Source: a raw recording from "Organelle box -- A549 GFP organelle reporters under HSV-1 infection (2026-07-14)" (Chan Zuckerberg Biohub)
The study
Live A549 human lung adenocarcinoma cells, each well carrying one GFP-tagged organelle marker, are left uninfected or infected with mCherry-tagged herpes simplex virus 1 at MOI 3 and imaged by spinning-disk confocal every 3 h.

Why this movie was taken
It is one uninfected control field (well A3) among 18 control and 32 infected fields with this marker, for comparison with infected wells; nobody chose it for what it shows. Top left: GFP, labelled ATG101 (autophagosome formation sites), but the name is doubtful: the pattern matches EDC4 (P-bodies) on its other plates, so two lines may have been swapped. Top right: label-free phase, one plane. Bottom left: virus mCherry, one plane; no virus was added here. Bottom right: Hoechst (DNA), one plane. Seven frames, at 0 to 18 h after virus was added to the infected wells; 0.351 µm per pixel. GFP is a maximum projection that may not span the cells' whole depth. Fluorescence is shown at gamma 0.7 with fixed contrast and may saturate; bleaching, drift and focus are uncorrected. Cells can move, divide or detach unseen between frames.

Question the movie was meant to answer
Without virus, how do the GFP pattern, cell shape, cell number and nuclei look over 18 h, and does anything change?

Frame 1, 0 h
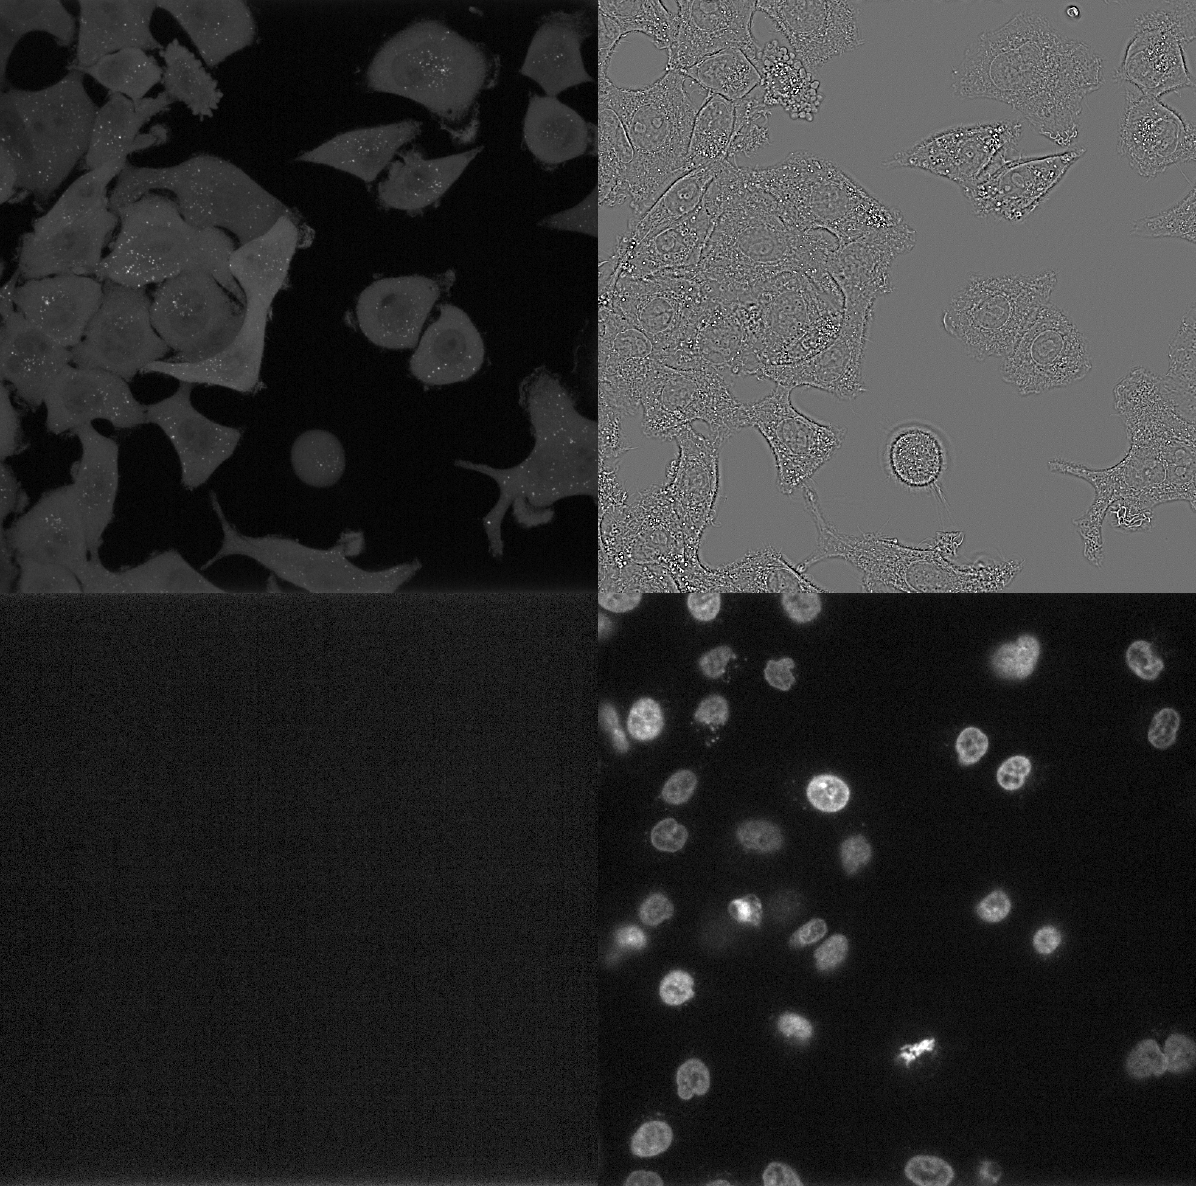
These A549 cells are an epithelial-like tumour line that spreads on the substrate, joins into islands and keeps cycling. Without virus, they provide the baseline against which HSV-1 effects on the tagged structure, nuclei and survival can be judged. The tagged protein lies in a diffuse cytoplasmic pool plus small puncta, whose number varies from cell to cell. If it is EDC4, the puncta are P-bodies, condensates of decapping factors and repressed mRNA; if it is ATG101, they are sites where the ULK1 complex starts autophagosomes. This frame cannot decide between them.

The culture is growing and mostly healthy: a packed island borders open substrate where flat, spread cells have room to migrate, and most nuclei are oval or lobed with textured interphase chromatin. One isolated cell is in mitosis, probably prometaphase or metaphase, having rounded up around an irregular bar of condensed chromosomes while a few thin fibres still tie it to the substrate. It keeps one bright punctum and roughly ten fainter ones. In other cells P-bodies disassemble before division [PMC3534667] and autophagosome initiation is repressed in mitosis [PMC7138195], so neither identity predicts many puncta here, and rounding changes how much of the cell is captured.

A heavily blebbed cell near the upper edge and one compact, bright nucleus in the island may be stressed or dying. The virus channel shows only background, as expected.

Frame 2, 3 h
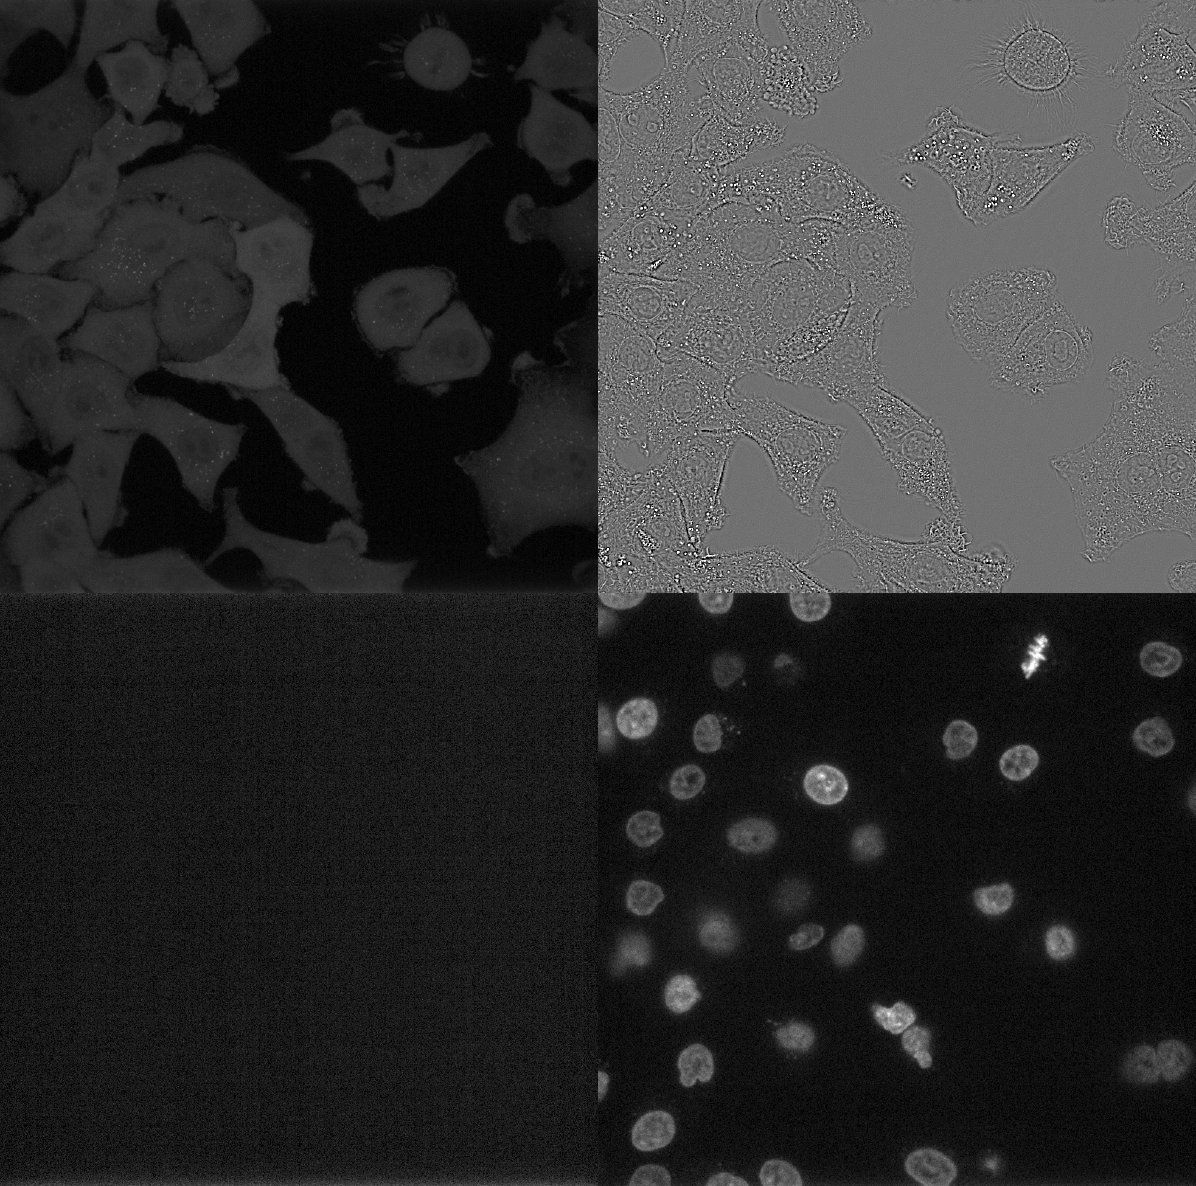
The culture keeps proliferating. The cell that was in mitosis has segregated its chromosomes: two nuclei now lie where the plate was, in flattened cytoplasm that has spread to meet the island. Their lobed outlines suit recent nuclear reassembly, though a segregation error is possible, and completed cytokinesis cannot be confirmed.

The large, spread cell near the top has entered mitosis. It has rounded up around a metaphase-like plate, leaving retraction fibres that keep it anchored for respreading. Its many puncta have almost gone while a diffuse pool remains, a same-cell change that fits P-body dissolution or reduced autophagy initiation. However, GFP and puncta have dimmed across the field, perhaps from bleaching or focus, although some island cells keep puncta.

The branched cell at the lower right has spread into a broad sheet around two closely paired nuclei. The blebbed cell persists with faint DNA, and the compact nucleus is gone from the plane, possibly shed. No virus signal appears.

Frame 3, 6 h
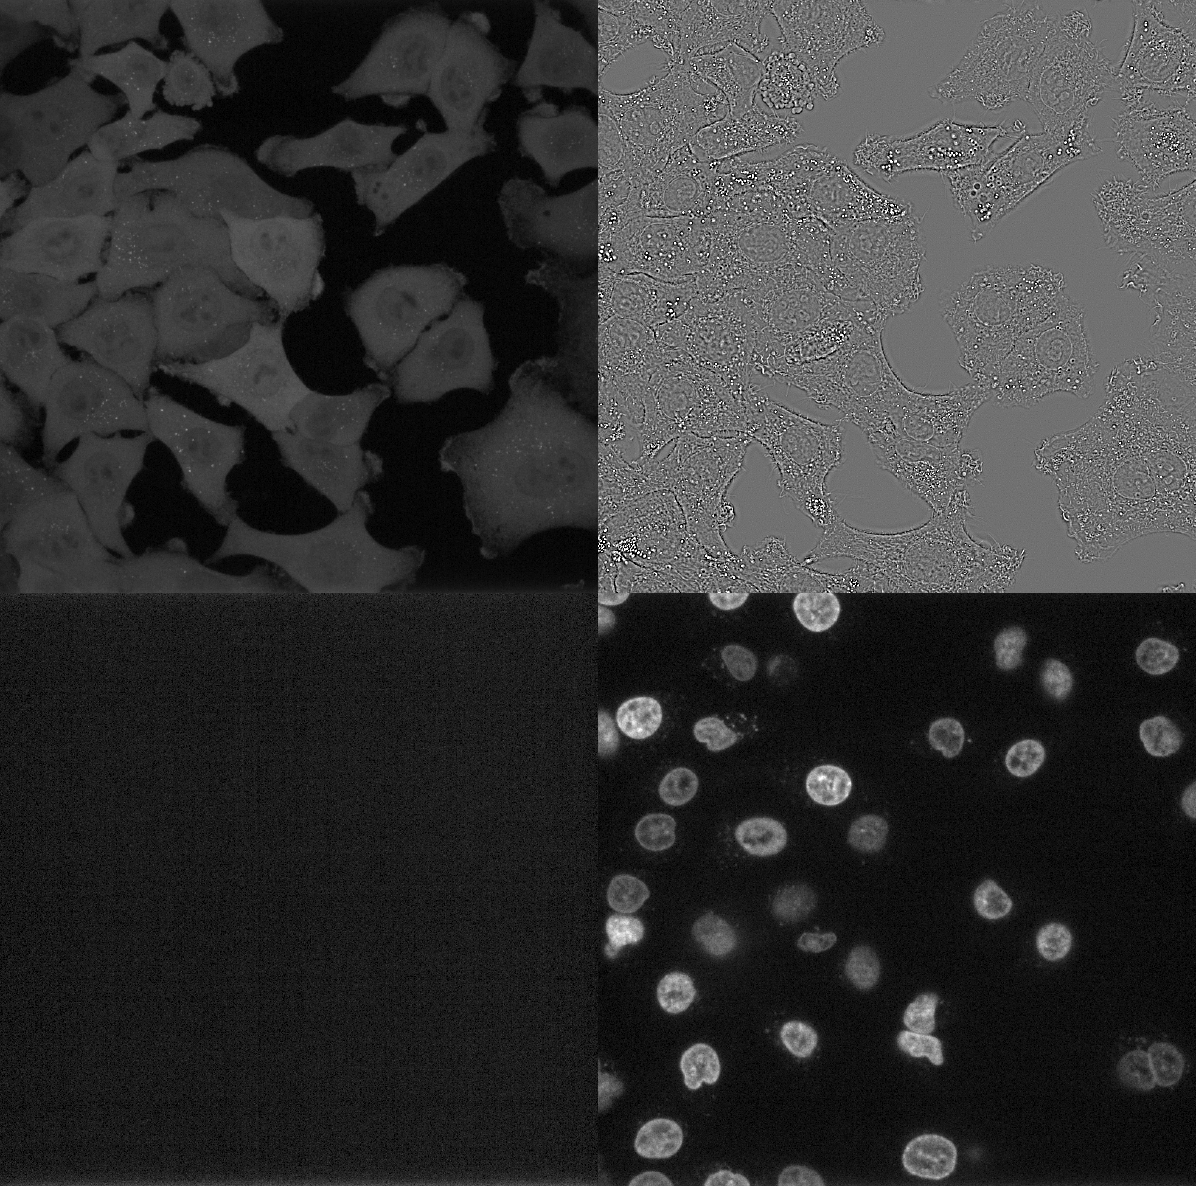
The top metaphase cell has finished dividing and returned to interphase within this 3 h gap. Its plate is replaced by two similar-sized nuclei with decondensed chromatin, and the rounded body by two flat, adjoining daughters where the retraction fibres had radiated. In other cells daughters respread along such fibres into their mother's footprint [PMC7614879], and the fibres probably guided respreading here. The daughters show few clear puncta, so recovery to the mother's original number is not evident. The diffuse pool may be re-condensing slowly, or dim puncta may be missed. Across the field the diffuse pool is back at its 0 h level, so the dip at 3 h was not bleaching, but bright puncta are still only about half as dense as at 0 h.

The earlier division's nuclei remain pressed together and irregular, but a contour in the GFP now seems to separate two cell bodies, favouring completed cytokinesis. By contrast, the broad cell at lower right still holds two touching nuclei in one undivided, punctate cytoplasm, so it is probably binucleate.

One cell of the upper free pair has round GFP-excluding vacuoles, while its partner has elongated. The blebbed cell persists with a faint nucleus, no fainter than at 3 h and probably lying mostly outside the Hoechst plane; it keeps its tagged protein inside an intact outline, so it is blebbing but not lysed. No virus signal appears.

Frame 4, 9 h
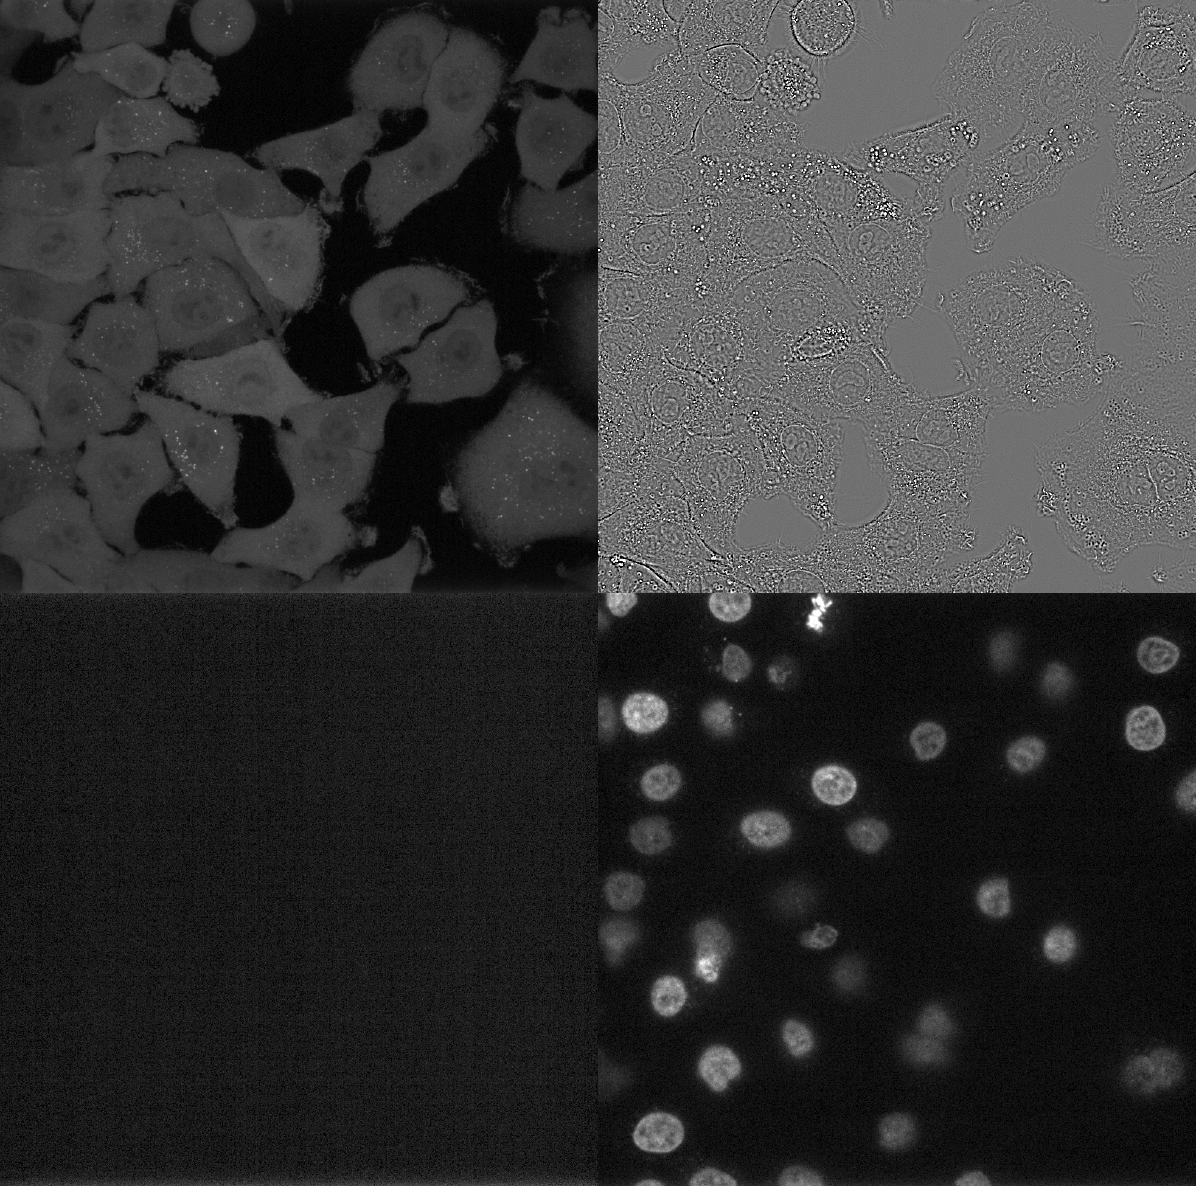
The culture is still cycling. The spread cell at the top edge, whose large nucleus was intact at 6 h, has entered mitosis: it is now round, with irregular, intensely Hoechst-positive chromosomes, probably in prometaphase. It retains several bright puncta, which weakens the earlier suggestion of near-complete loss in mitosis; dissolution may come later or vary between cells. The broad cell at the bottom edge probably divided unseen, since two smaller nuclei in separate bodies replace its single large one, although a neighbour could have migrated in.

Puncta stand out more in many interphase cells, including the binucleate cell. Assembly may have increased, but blurrier, dimmer nuclei indicate a focus change, so part of the gain could be optical.

A clearer boundary between the earlier daughters strengthens the case for cytokinesis. The upper free pair has spread to touch its neighbours. The blebbed cell is still covered in blebs, but more of its mottled nucleus now lies in the Hoechst plane and its GFP pool is retained, so neither membrane rupture nor a collapsed, pyknotic nucleus is seen. A bright, clumped DNA body beside one island nucleus may be another, dying cell's remnant. No virus signal appears.

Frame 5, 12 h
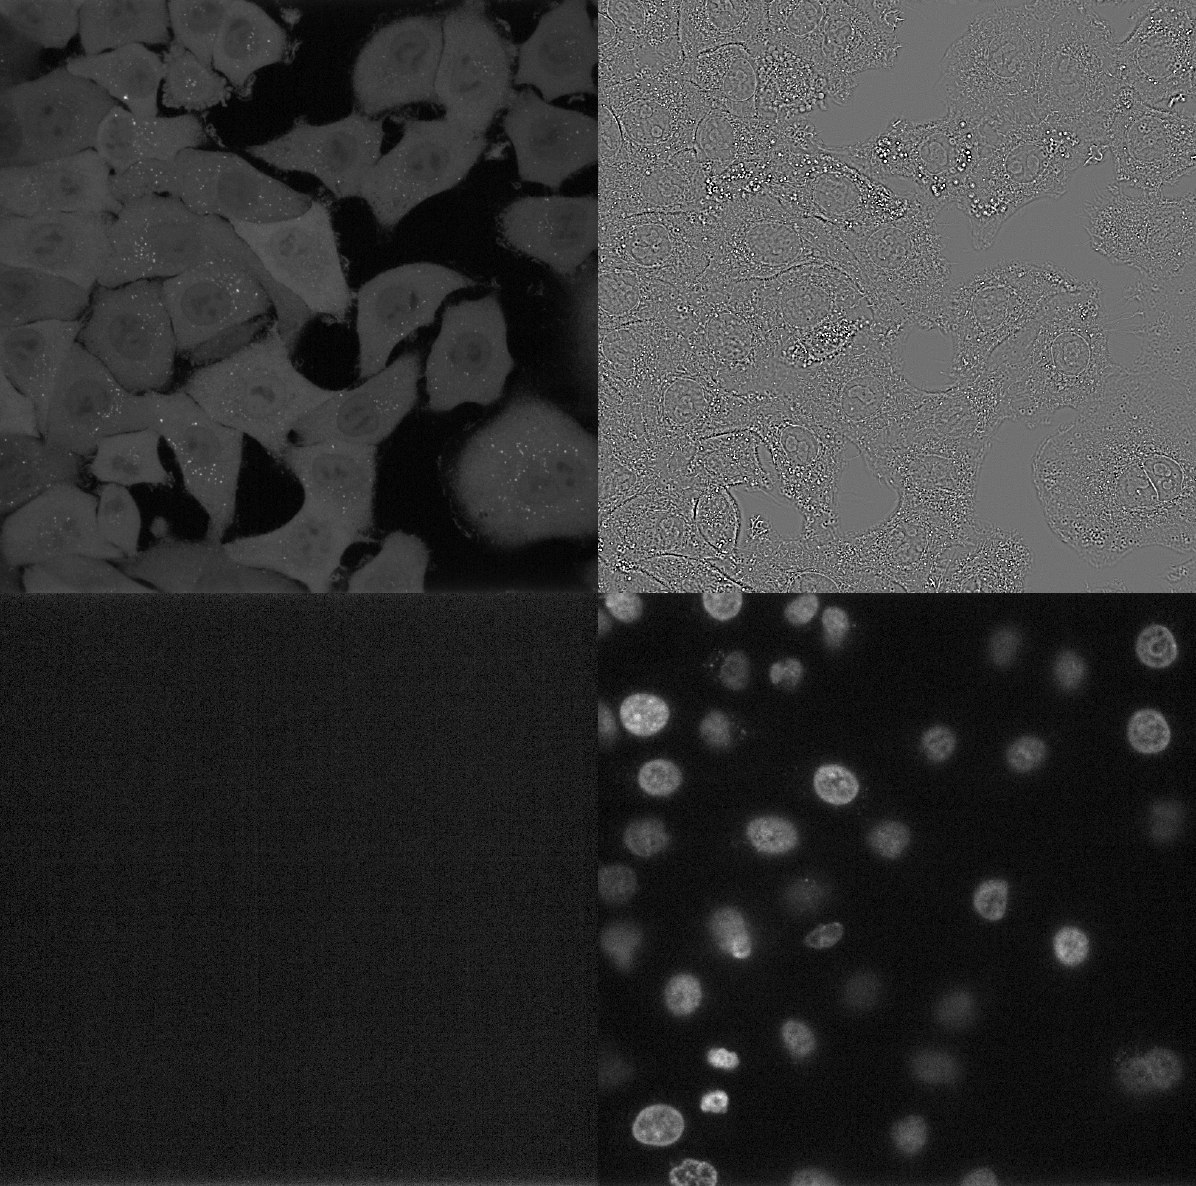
The culture continues to divide and respread. The mitotic cell at the top edge has completed chromosome segregation: two decondensed nuclei now sit in flat, neighbouring bodies. Puncta are visible in these daughters, especially the right-hand one, so this lineage has kept or rebuilt them within 3 h. In the lower-left island, the cell with the notched nucleus has also divided, leaving two small, separated bodies with compact, bright nuclei, probably in late telophase or early G1. These show few puncta. At the bottom edge, coarse chromatin strands mark a nucleus in prophase.

The first division's nuclei have moved apart into distinct cells, confirming separation, whereas the binucleate cell remains undivided and punctate.

The blebbed cell is still blebbing around its whole margin, but it now looks less likely to be dying: its nucleus is brighter, larger in the Hoechst plane and lobed rather than fragmented, and its puncta have become larger and brighter. Twelve hours of blebbing without lysis fits a contractile, poorly attached living cell, perhaps after an abnormal mitotic exit. The bright DNA body beside an island nucleus shows a smaller, dimmer section, which a change in its depth could explain as well as degradation. No virus signal appears.

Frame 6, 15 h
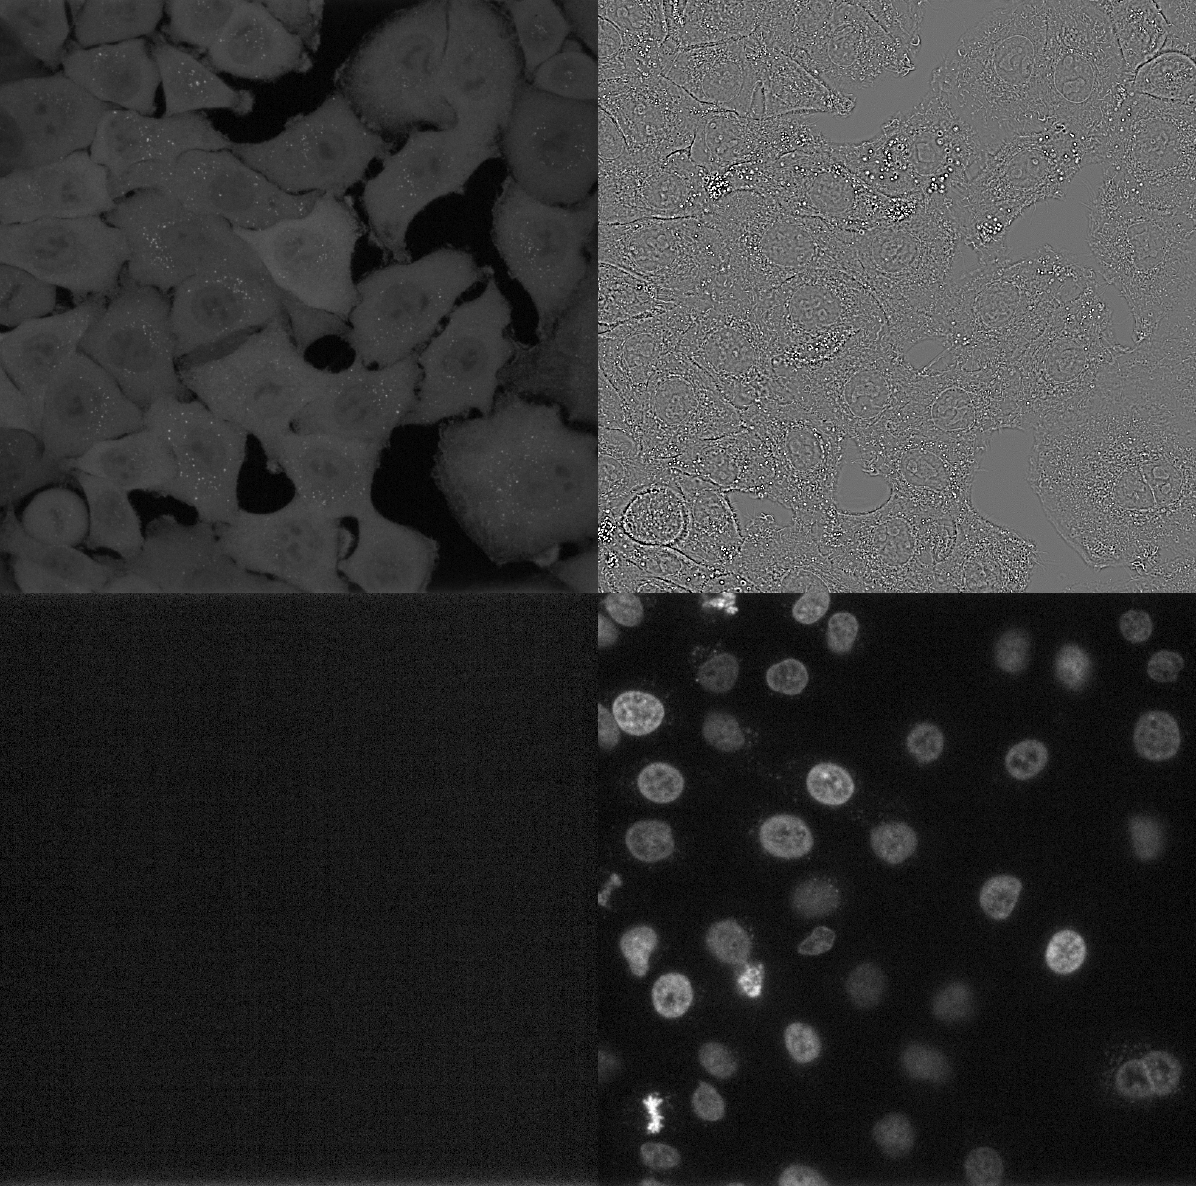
The culture is still dividing, and its cells are spreading to close the gaps between them, covering almost nine-tenths of the field against three-quarters at 12 h. In the lower-left island, the large interphase cell has rounded up around a metaphase plate, and its few bright puncta are no longer evident against the diffuse pool. This fits mitotic dissolution of P-bodies or reduced autophagy initiation, but puncta also look dimmer across the whole field in this frame and the cell had few to lose, so it is weak evidence. Strongly condensed, irregular DNA at the top and left edges probably marks two more mitoses.

The prophase nucleus at the bottom edge is gone and a smaller interphase nucleus lies close by, so that cell has probably divided, though its second daughter is uncertain. The pair just above the metaphase cell has flattened and its nuclei have decondensed, confirming mitotic exit, but few puncta have returned. Near the upper-right edge, two smaller nuclei in adjoining bodies replace one, so that cell probably divided within the gap.

Where the blebbed cell lay there is now a flat, punctate cell with a smooth oval nucleus, so it has probably stopped blebbing and respread. The bright DNA body is again large and clumped; it is probably a dying cell's remnant. The binucleate cell remains undivided and punctate. No virus signal appears.

